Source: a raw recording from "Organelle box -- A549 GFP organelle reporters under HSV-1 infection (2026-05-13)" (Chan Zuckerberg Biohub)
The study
Live A549 human lung adenocarcinoma cells, each well carrying one GFP-tagged organelle marker, are filmed uninfected or infected with mCherry-tagged herpes simplex virus 1 at MOI 3, on a spinning-disk confocal.

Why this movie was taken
It is one of several uninfected control fields of well A3, for comparison with infected well B3; nobody chose it for what it shows. Four panels of one field: top left, GFP-LAMP1 (lysosome marker), a maximum projection that may not span the cells' whole depth; top right, label-free phase reconstructed from brightfield, one plane; bottom left, the viral mCherry channel, which reports infected cells, one plane; bottom right, Hoechst (DNA), one plane. Scale 0.352 µm per pixel. Eight frames, every 3 h from 0 to 21 h, timed from virus addition to the infected wells; this well received none. Cells can move, divide or detach unseen between frames. Contrast is fixed, fluorescence is shown with gamma 0.7, and the brightest parts can saturate. Bleaching, drift and focus are uncorrected, so brightness changes need caution. Fields of one well may overlap and are not independent replicates.

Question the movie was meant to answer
Without virus, how do the LAMP1 signal, cell shape and coverage, nuclei and the mCherry channel look over 21 h, and does anything change?

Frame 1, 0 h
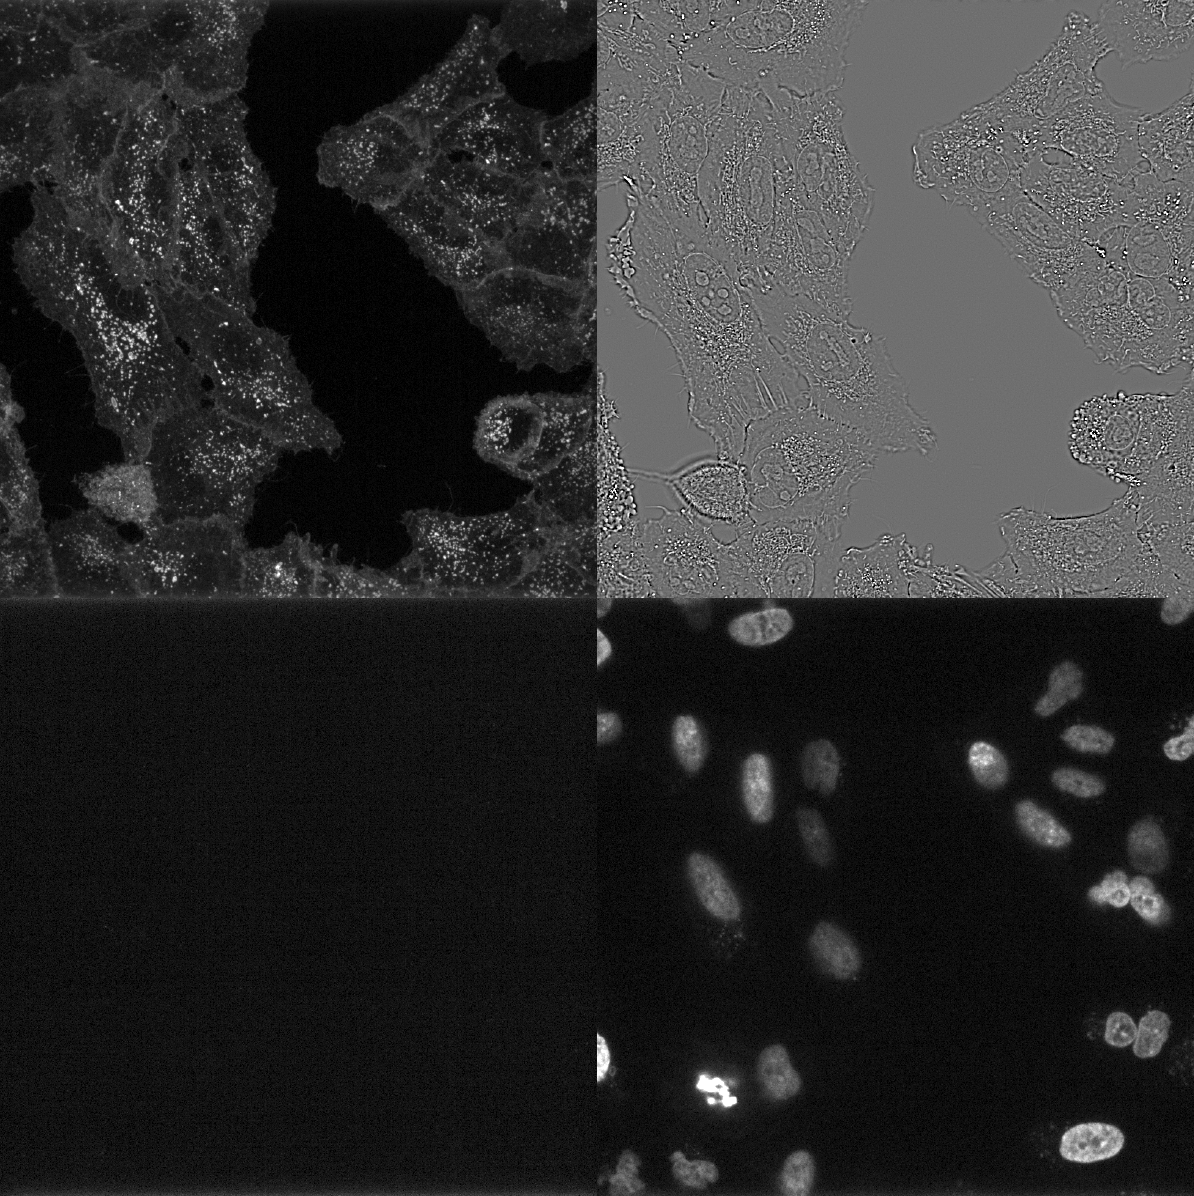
These A549 cells are lung epithelial tumour cells that spread flat and adhere to one another, and here they form islands separated by bare substrate. LAMP1 is a heavily glycosylated protein of the lysosome's limiting membrane. It travels there from the Golgi, partly by way of the plasma membrane, so GFP-LAMP1 marks the degradative, nutrient-sensing compartment. Its bright puncta crowd around many nuclei and thin out toward the edges, as expected when microtubule motors balance inward and outward transport. Fainter signal outlines cell borders, probably a surface pool that tagged overexpression may enlarge.

Without virus, this well shows how lysosomes, shape and nuclei behave through growth and imaging alone. The mCherry channel is dark, so no infection is reported.

Most cells look healthy and in interphase, with smooth oval nuclei and visible nucleoli, though a few nuclei are lobed, and some sit in close pairs that could be recent sisters or binucleate cells. One small, rounded cell at an island's lower edge differs: its DNA is condensed into intensely Hoechst-bright clumps and its LAMP1 looks diffuse. It could be in mitosis or dying; later frames may tell. Faint Hoechst specks beside some nuclei, one group near a dense lysosome cluster, may be dye trapped in acidic lysosomes.

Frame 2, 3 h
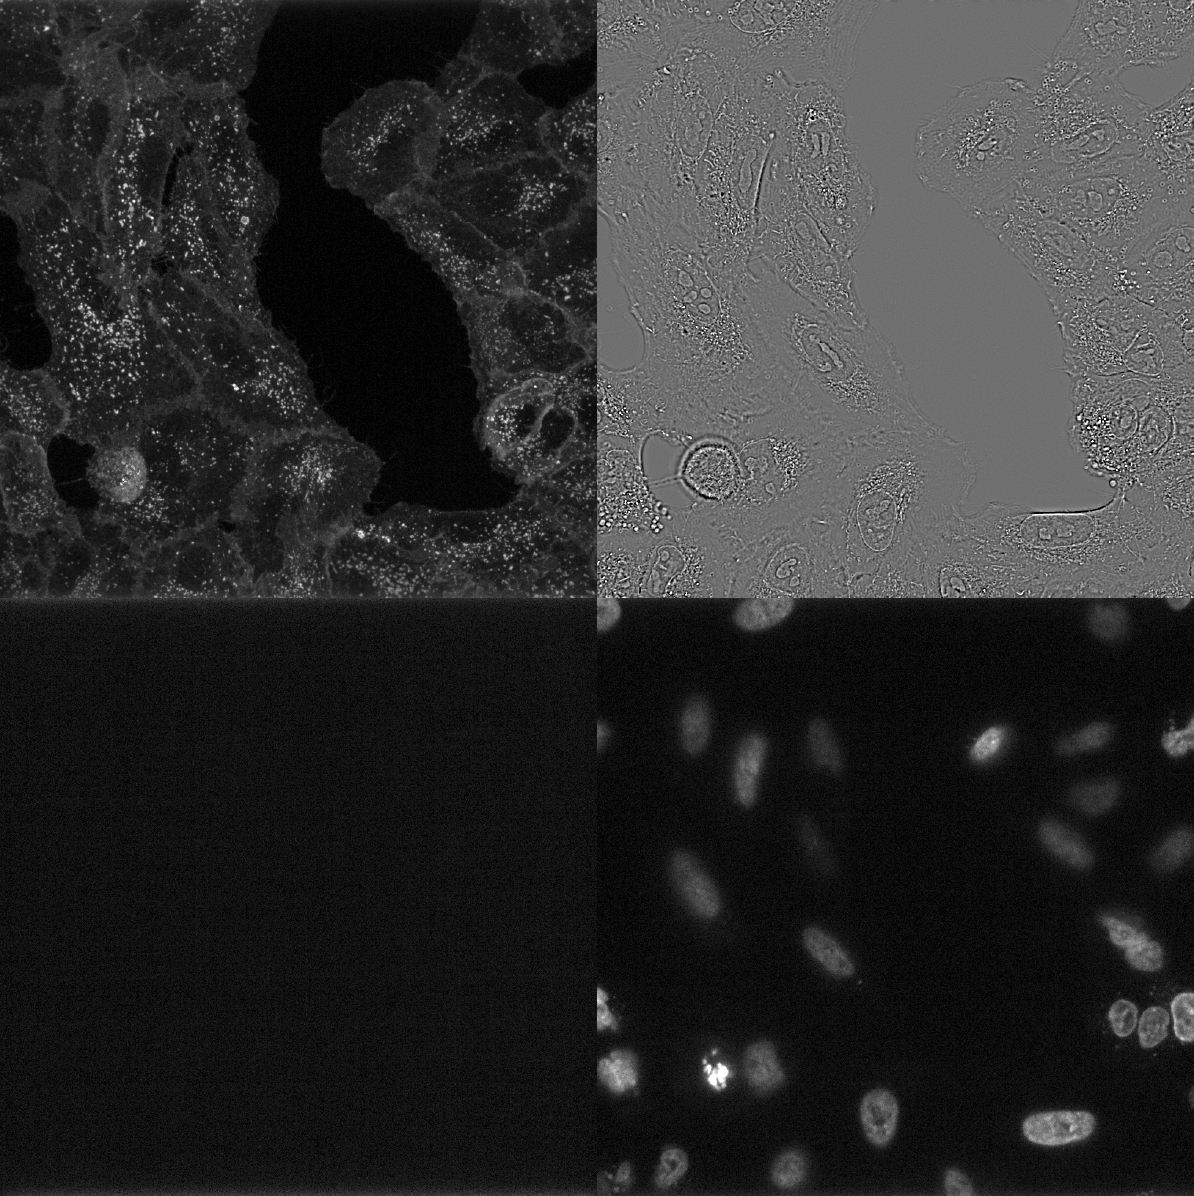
The cells are spreading and moving into bare substrate, so the islands are joining up. The broad left-hand cell has flattened outward, a cell now fills part of the gap's lower end, and the upper-right island has met the compact cells below it. This probably reflects actin-driven lamellipodia, with adhesions pulling cells along, rather than growth in number; no division is visible. Contact isn't uniformly tight, since a narrow slit has opened between two cells in the left island.

LAMP1 puncta remain abundant, but in the broad left-hand cell they are less densely clustered, perhaps because its lysosomes spread out as the cell flattened.

The rounded cell is now nearly spherical, with its DNA still in bright, more separate clumps. Normal mitosis usually takes about an hour, so condensed DNA at both 0 and 3 h suggests either mitosis that has stalled or slow death. The cell's smooth, unblebbed outline and the thin fibre still anchoring it fit a stalled mitosis better, because dying cells usually bleb and fragment, but nothing here reports the spindle or caspases. Other nuclei keep smooth outlines; their dimmer, blurrier Hoechst is probably focus. mCherry remains dark.

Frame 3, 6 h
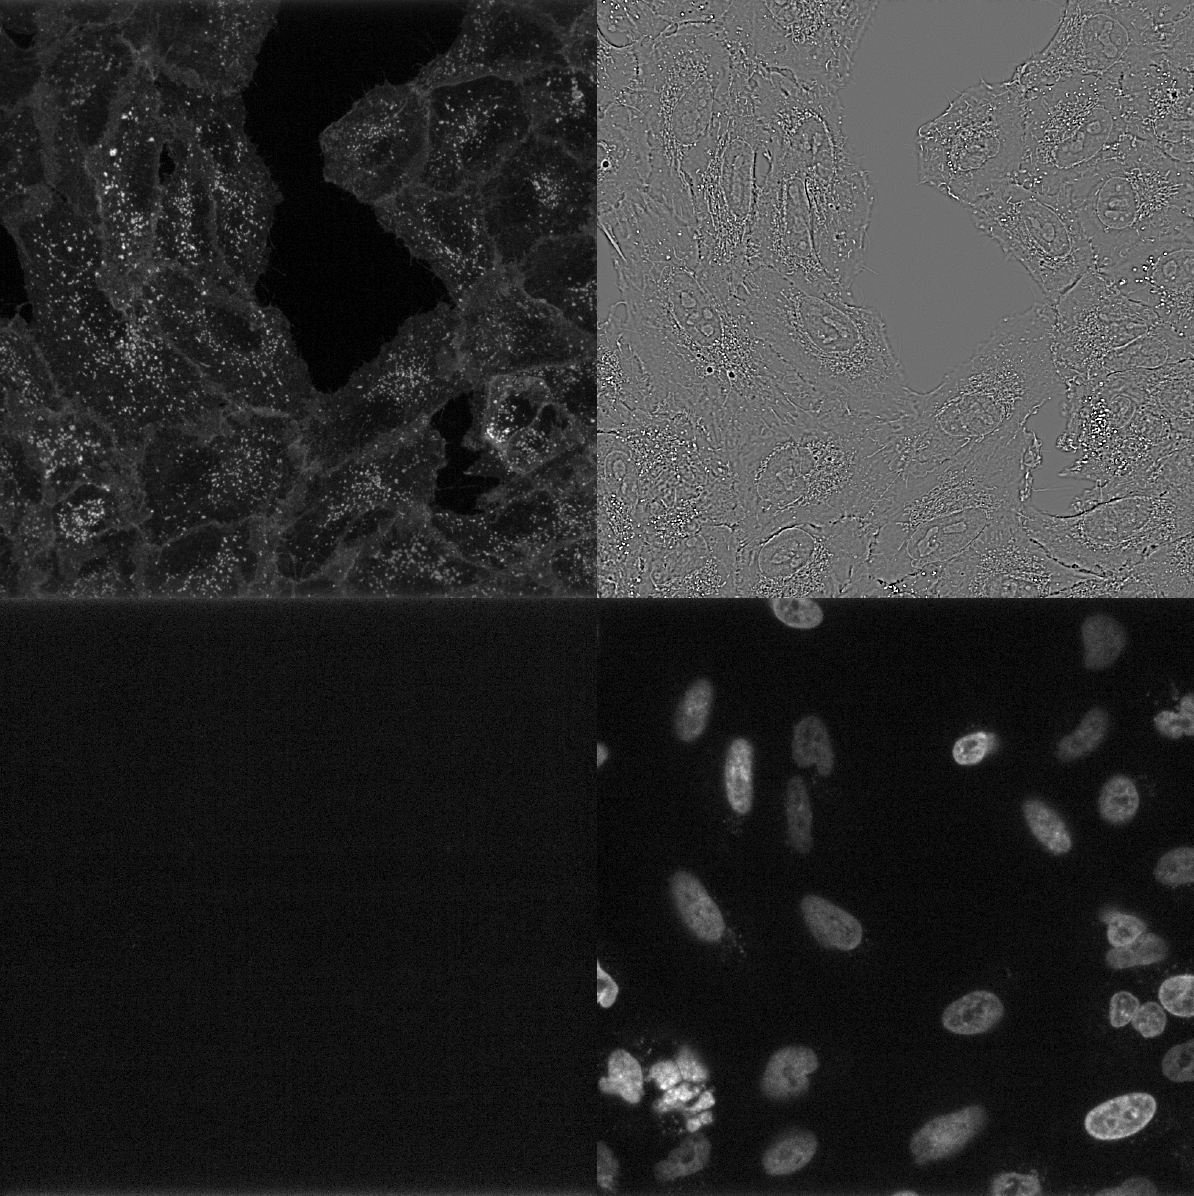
The small rounded cell has probably left a prolonged mitosis, abnormally. In its place lie rounded, less condensed nuclear bodies in two groups, and a thin LAMP1-lined border runs between them: a lobed nucleus on one side, a cluster of fragments on the other, each with its own crowd of discrete lysosomes. That looks like two flat, adjoining cells. Chromosomes that segregate badly can gather separate envelopes as a cell exits mitosis, leaving many micronuclei, and respreading with punctate lysosomes suggests living cells. If both came from the rounded cell, it divided aberrantly; slippage, which is exit without cytokinesis [PMC6274067], would leave one cell. Because the change happened between frames, a neighbour may instead have moved in.

The islands have now joined across the lower gap. A cell with a smooth oval nucleus bridges them, leaving a small pocket of bare substrate beneath it. It probably crawled up from the lower edge, where a similar nucleus is gone, so no division is needed. The slit in the left island has shrunk to a small hole as its borders re-meet.

LAMP1 stays punctate, with a few larger spots in one left-island cell. Sharper nuclei probably reflect focus. mCherry remains dark.

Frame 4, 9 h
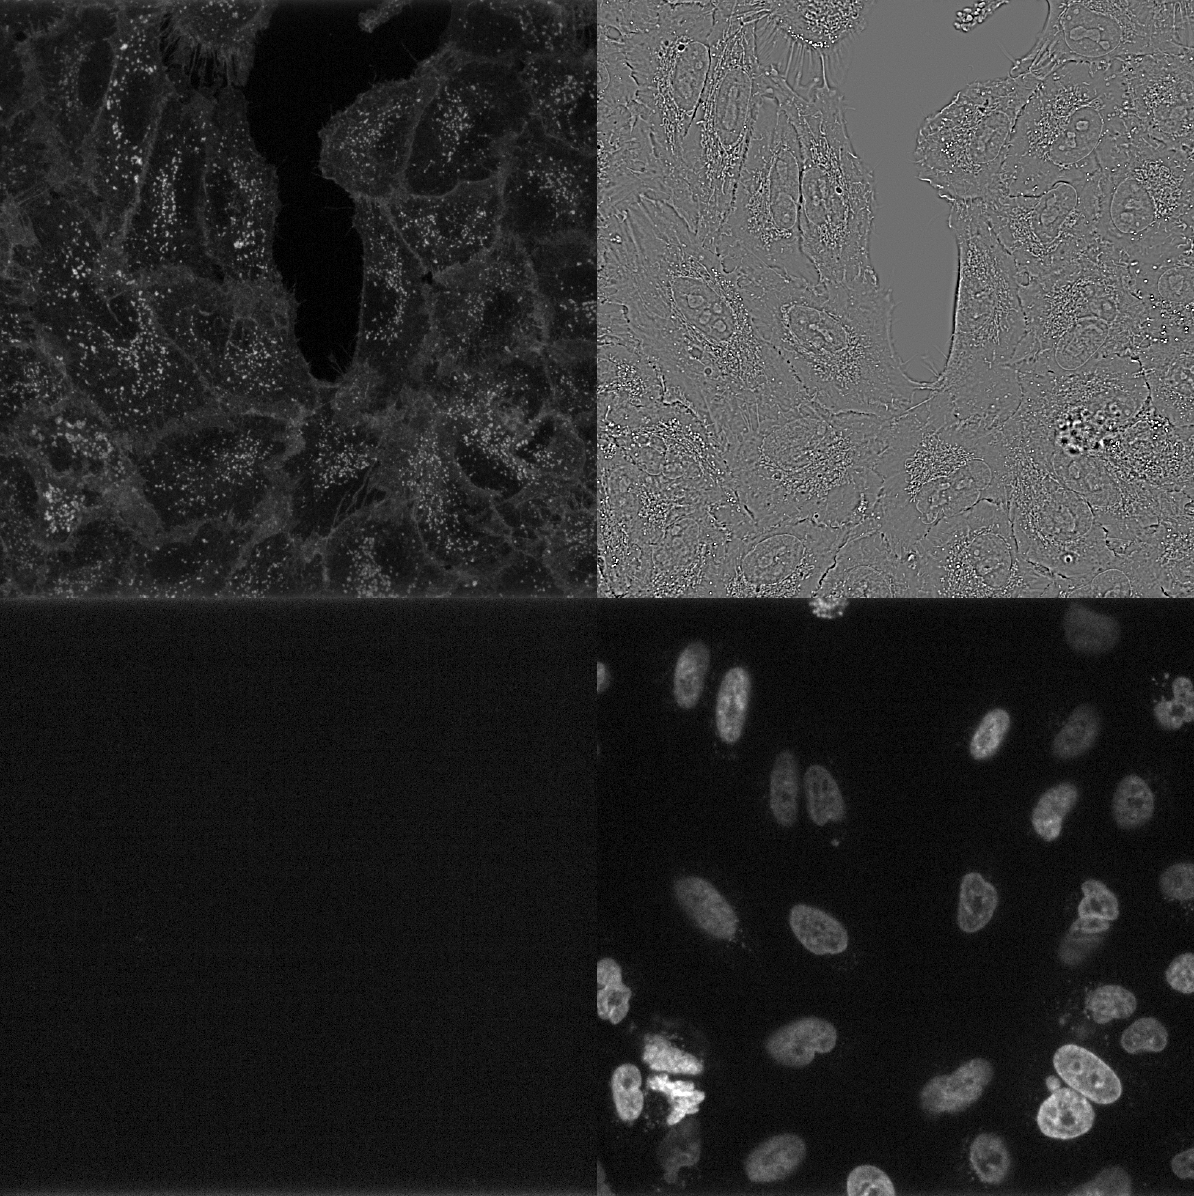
The monolayer keeps closing by migration, and one cell now appears to be entering mitosis. At the top edge, a cell whose nucleus was smooth has drawn in, trailing LAMP1-bearing retraction fibres, and its chromatin has become coarsely clumped. This fits mitotic rounding, in which focal adhesions disassemble as chromosomes condense, though the cell is cut off by the field.

Cells have advanced from the right and narrowed the main gap. The bridging cell probably crawled upward, and its smooth, concave free edge suggests tension along an actin-rich margin. The lower pocket has filled and the left island's hole has closed. A vesicle-rich body near the former pocket has no compact bright DNA, so it may be debris or vacuolated cytoplasm.

Below it, a second large bright nucleus, with a small DNA body beside it, now touches the one already there. Together they hold about twice the Hoechst signal of that single nucleus at 6 h, so a cell with a possible micronucleus probably crawled in; division would have shared out the same DNA.

The bright nuclear bodies in the lower-left island lie in two ragged groups. No rounded cell surrounds them, and the lysosomes stay in separate clusters beside each, so they look like interphase nuclei of two neighbours rather than separating chromosomes. mCherry stays dark.

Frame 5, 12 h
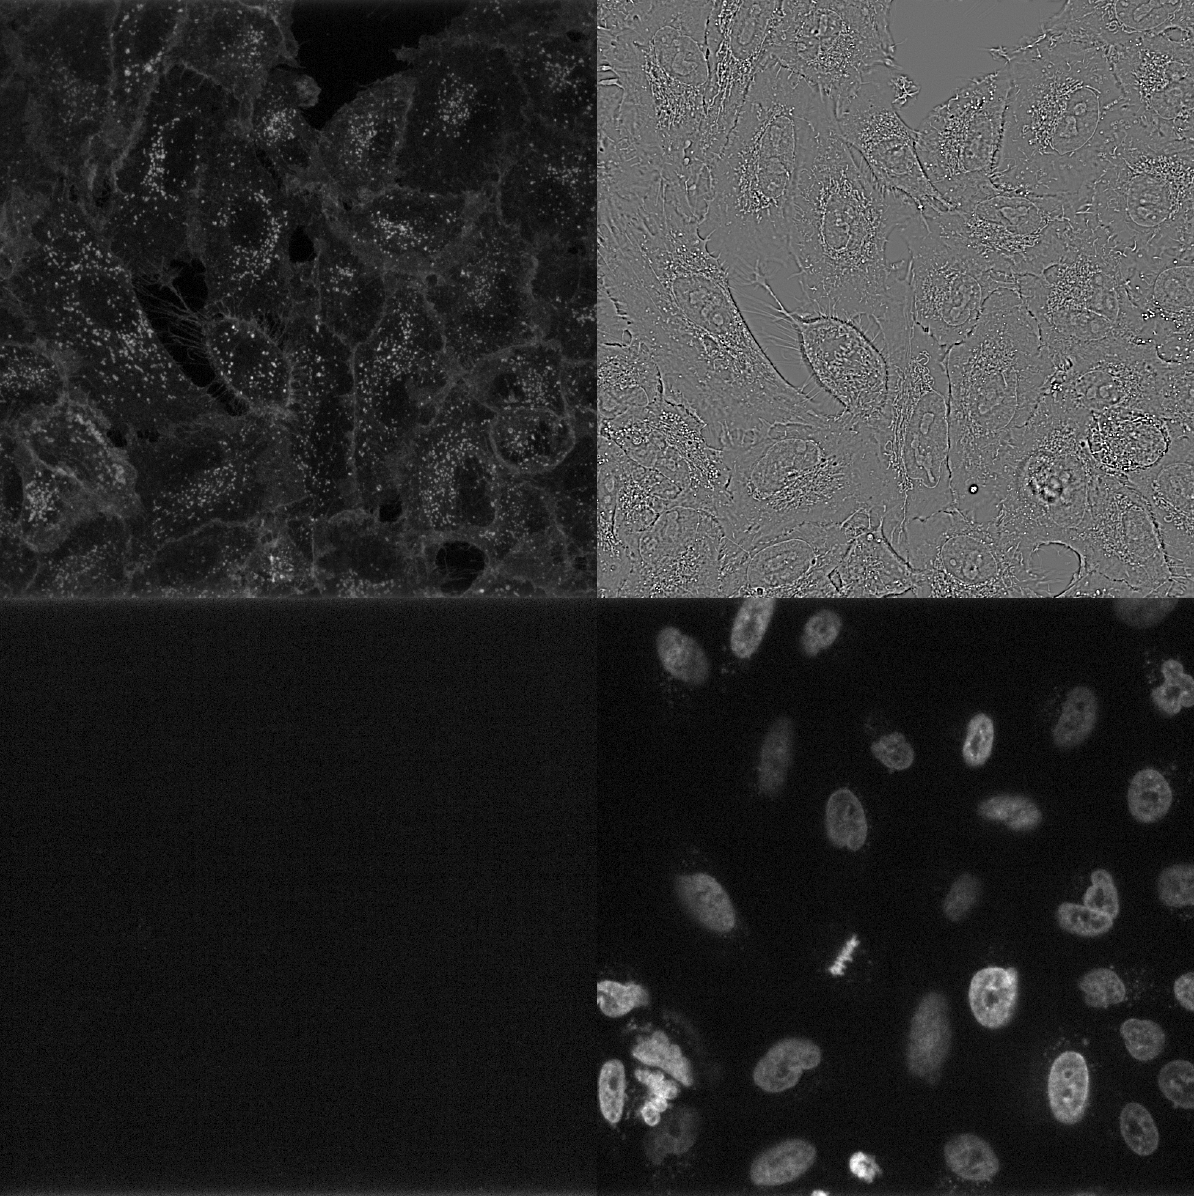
Division is now unmistakable: the cell with the smooth oval nucleus beside the broad left-hand cell has reached metaphase, its chromosomes aligned in a narrow plate seen edge-on. It has drawn in, opening a slit spanned by LAMP1-bearing retraction fibres, which probably keep it anchored and guide respreading. Its lysosomes remain discrete puncta around the chromosomes.

The clumped top-edge cell is gone. Two small, smooth nuclei, one near that edge and one beside the gap, may be its daughters, but the division went unseen and the second could have another origin. At the bottom edge, two compact bright DNA masses could be separating chromosomes; one is cut off, so dying cells aren't excluded.

Migration has closed most of the main gap, leaving about 5% of the field bare, while rounding and shifting contacts leave small new holes.

In the lower-left island, a bright LAMP1 border now runs cleanly between the two groups of nuclear bodies, so they belong to two adjoining cells: one with an elongated, lobed nucleus, the other with a fragmented nucleus cupping a compact lysosome cluster. The pair could be the unequal products of the abnormal mitosis, or one product beside a neighbour. mCherry stays dark.

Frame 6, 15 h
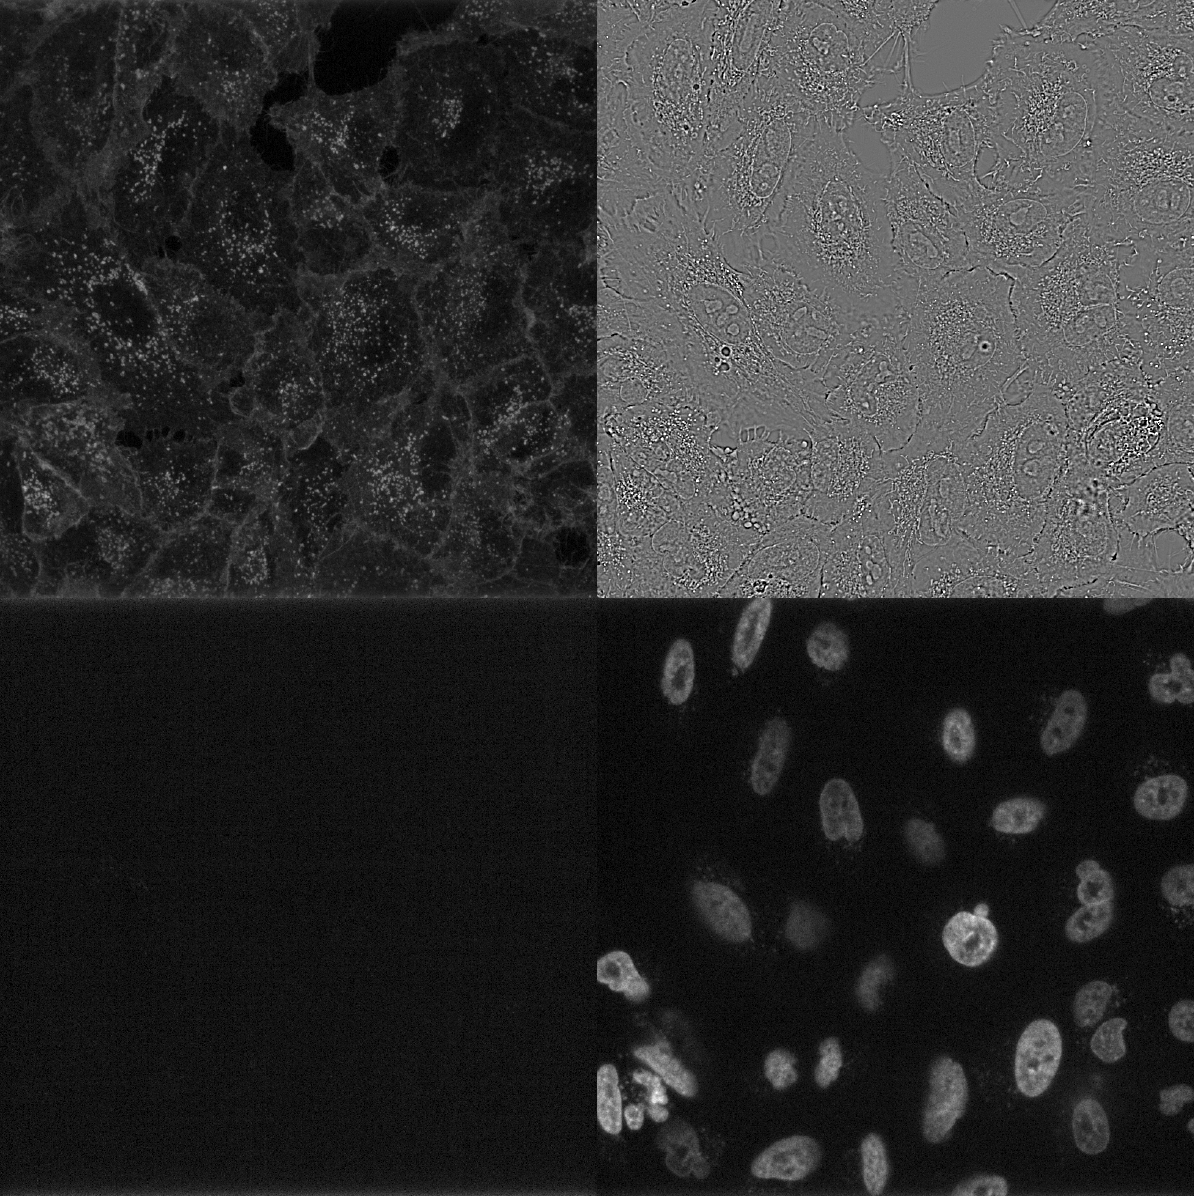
The metaphase cell has divided. Two nuclei now lie on either side of where its plate stood, about 31 µm apart and separated along the former spindle axis, and both daughters have flattened enough to refill the slit. Each carries dispersed LAMP1 puncta, so both inherited lysosomes. Their faint, blurred Hoechst probably means they sit out of the focal plane.

The cell just below probably completed a whole division unseen, since two small, mottled nuclei in adjoining cells replace its single kidney-shaped nucleus, each with a little over half its Hoechst signal. At the bottom edge, a smooth nucleus where condensed DNA lay favours mitosis over death.

Respreading daughters close space, yet a strip has opened beside the main gap, where a cell has shifted or left. The large central nucleus bears a distinct bud; it is probably the nucleus that had a small DNA body beside it at 9 h, which makes a lasting micronucleus or nuclear bud likely.

In the lower-left island, the LAMP1 border still divides the two cells. One nucleus now looks smoother and elongated, while its neighbour stays in fragments, so the damage is unequal between them. mCherry remains dark.

